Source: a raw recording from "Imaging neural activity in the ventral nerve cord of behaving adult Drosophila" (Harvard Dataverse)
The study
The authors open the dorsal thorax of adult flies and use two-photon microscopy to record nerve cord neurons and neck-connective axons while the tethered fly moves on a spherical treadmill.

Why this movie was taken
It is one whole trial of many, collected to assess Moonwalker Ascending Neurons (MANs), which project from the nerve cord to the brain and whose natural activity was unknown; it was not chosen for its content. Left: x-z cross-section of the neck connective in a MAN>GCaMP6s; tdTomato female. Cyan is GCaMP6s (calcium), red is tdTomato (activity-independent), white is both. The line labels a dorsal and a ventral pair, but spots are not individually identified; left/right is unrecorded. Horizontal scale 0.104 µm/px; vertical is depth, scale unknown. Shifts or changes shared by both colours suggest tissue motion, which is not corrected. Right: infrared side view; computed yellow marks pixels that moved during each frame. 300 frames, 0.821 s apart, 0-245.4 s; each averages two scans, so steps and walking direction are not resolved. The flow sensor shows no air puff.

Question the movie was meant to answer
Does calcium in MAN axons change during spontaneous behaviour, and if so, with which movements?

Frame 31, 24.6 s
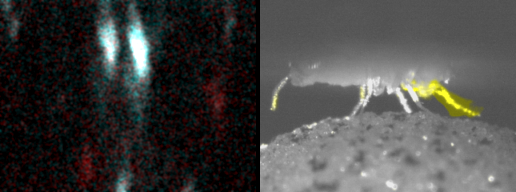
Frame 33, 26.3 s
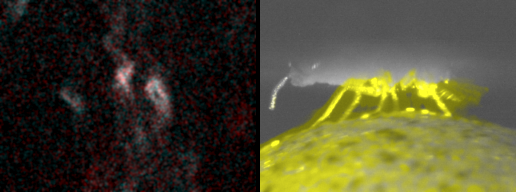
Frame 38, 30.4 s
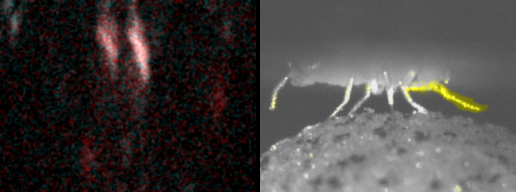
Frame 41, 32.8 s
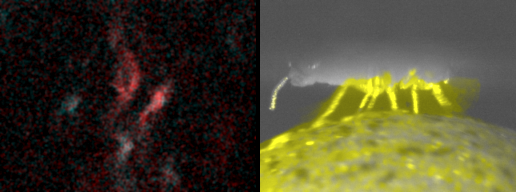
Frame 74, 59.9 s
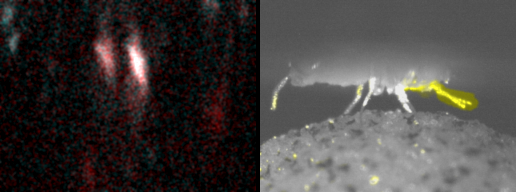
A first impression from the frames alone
Calcium surges in the axon pair go with movement of the rear appendage, not with walking. Seen: the appendage is not simply shaken by walking. It is marked as moving at 48.4, 160.9, 182.2, 213.4, 238.0 and 244.6 s, when the pair's GCaMP6s balance is raised. It is little marked during vigorous walking at 162.5, 177.3, 188.8, 202.7 and 230.6 s, when calcium is low. The earlier notes measured a correlation of 0.53 with the frame-to-frame calcium change, and 0.40 in a later trial of the same fly. Exceptions: it is marked with low calcium at 0.0, 6.6, 139.5 and 174.8 s, although strong surges follow 6.6 and 139.5 s within about 3 s. Inference: these ascending axons may report rear-body or abdominal movement, or a leg push that jolts the rear, rather than locomotion as such. The appendage is unidentified and the link was found after looking.

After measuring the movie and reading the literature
Fly's abdomen often tugs as moonwalker axons light up
In four recordings from three flies, 50 of 68 sharp calcium rises in the upper "moonwalker" axons came within about a second of a movement of the rear of the abdomen, which may simply be part of the whole-body push against the ball already known to go with these neurons.

The test that would decide the meaning, fitting abdomen, leg pose and ball rotation together at full rate, cannot be run on these files. What follows is an association.

The first reader saw calcium in the bright axon pair rise when a thin filament behind the fly moved. In this movie the filament's tint correlates with calcium change (r=0.52; best chance alignment 0.17), and ball and leg tint barely do (0.04-0.13). Sixteen of 17 calcium onsets coincide with rear movement (p=0.004). Two of the reader's six supporting frames fail.

The filament hangs from the abdominal tip and is not a leg. I treated it as a pointer to abdominal movement and tracked the abdominal surface in two flies that lack it. Coincident onsets were 13/17 in a later trial of the same fly, 10/15 in fly 3 and 11/19 in fly 4, the last not significant by this measure (p=0.079) but so by displacement alone (10/19, p=0.043). Together 50 of 68 onsets coincide. The converse is weaker: 40 of 87 large rear swings had a calcium rise, and 27 had none or a fall. Rear movement is therefore neither sufficient for a surge nor always seen with one.

The red channel hardly follows (0.03-0.18), and fly 3's ventral spot is flat; fly 4's ventral pair follows weakly. In three fly-3 onsets inspected, the posterior ventral edge retracts while the tip bristles look still. Head patches mostly do not move with calcium change, except in fly 4 (0.22, null 0.11), where a shared body shift remains possible.

The source paper links dMAN events to pushes with all six legs (PMC6197219), and a later screen finds push and backward-walking coding (PMC10076225). The abdominal tug is probably part of that manoeuvre. Rear displacement still explains some calcium change after crude ball and leg measures (partial r 0.27-0.40), but these saturate, and by tip position the level effect vanishes in the main movie (0.14). In sustained stillness rear position carries no information in any trial. I therefore give abdomen-specific signalling only 20%.

'Not with walking' is too strong here, since smoothed leg and ball tint reach 0.47-0.55 in this movie.

Averaging two scans per frame hides the order of events but should affect both colours, so it is unlikely to create the link. What remains as new is narrow: in three flies a movement of the rear abdomen accompanies most sharp dMAN calcium rises. Muscle contraction, cause and independence from the push are untested.

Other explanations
1) dMANs follow abdominal contraction or posture in its own right. For: instantaneous partial correlation of rear displacement after crude ball and leg measures, 0.40, 0.31, 0.27, 0.31 (null max 0.10-0.16); level partial 0.61, 0.64, 0.66 in three trials. Against: level partial by tip position is only 0.14 in the main movie (null max 0.34; 0.63 by tint); fly-4 tint partial 0.11 is within its null (0.16); the ball and leg measures saturate; 27/87 swings have no rise. About 20%.
2) Mechanical recoil: the legs push and the abdomen is dragged or pressurised. This is a version of the best explanation and is counted inside its 60%. For: single-frame timing, fly-4 head shift. Against: anterior patches mostly do not move; not decisive.
3) General arousal or vigorous walking. For: convolved leg/ball tint in the main movie. Against: within the null in the other three trials. About 15%.
4) Imaging artefact from tissue motion. Against: red channel and four of five side spots and fly 3's ventral spot are null; but fly 4's ventral pair correlates weakly (0.35 and 0.30; null 95% 0.23 and 0.31), which could be real activity or bleed from motion. About 5%.

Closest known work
Nearest is PMC6197219 (opened): dMAN events with six-leg pushes. Same: same recordings and brief surges at a bracing act. Differs: behaviour quantified as ball rotation, abdomen not described. Left as new: only the coincident abdominal movement.
PMC10076225 (opened): MANs encode pushing and backward walking, more weakly forward walking. The abdomen was tracked there, but no abdominal coding by MANs was found in the passages read; its extended data and supplement were not seen.
PMC9411199 (opened): abdomen passages concern feeding and dye.
PMC7710706 and PMC5702315: not opened (titles and abstracts only).

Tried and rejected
Appendage as a leg or proboscis: rejected. Appendage merely shaken by walking: crude locomotion explains 5-33% of rear signals. Ball edge as a push measure: too noisy. A 'ball still' split by the 35th percentile was wrong for fly 3; redone at a fixed threshold. Anterior abdomen patch could not be tracked in fly 1 (78% and 18% failures); the abdomen patch there includes the appendage, so it is not independent. The highlight patch in flies 3 and 4 was chosen after several were tried; all forward-shift patches are now listed and agree.
Processing: each image is a mean of two scans and each behaviour picture one snapshot, with about 1 frame sync error. This can blur or hide order, and a cross-section can lose the axon when tissue moves, but it should affect both colours; the ratio and red control argue against it creating the link. Tint is a computed threshold and could exaggerate small flicker of the bright filament; displacement of the filament and of the abdomen in other flies repeats the link without tint.

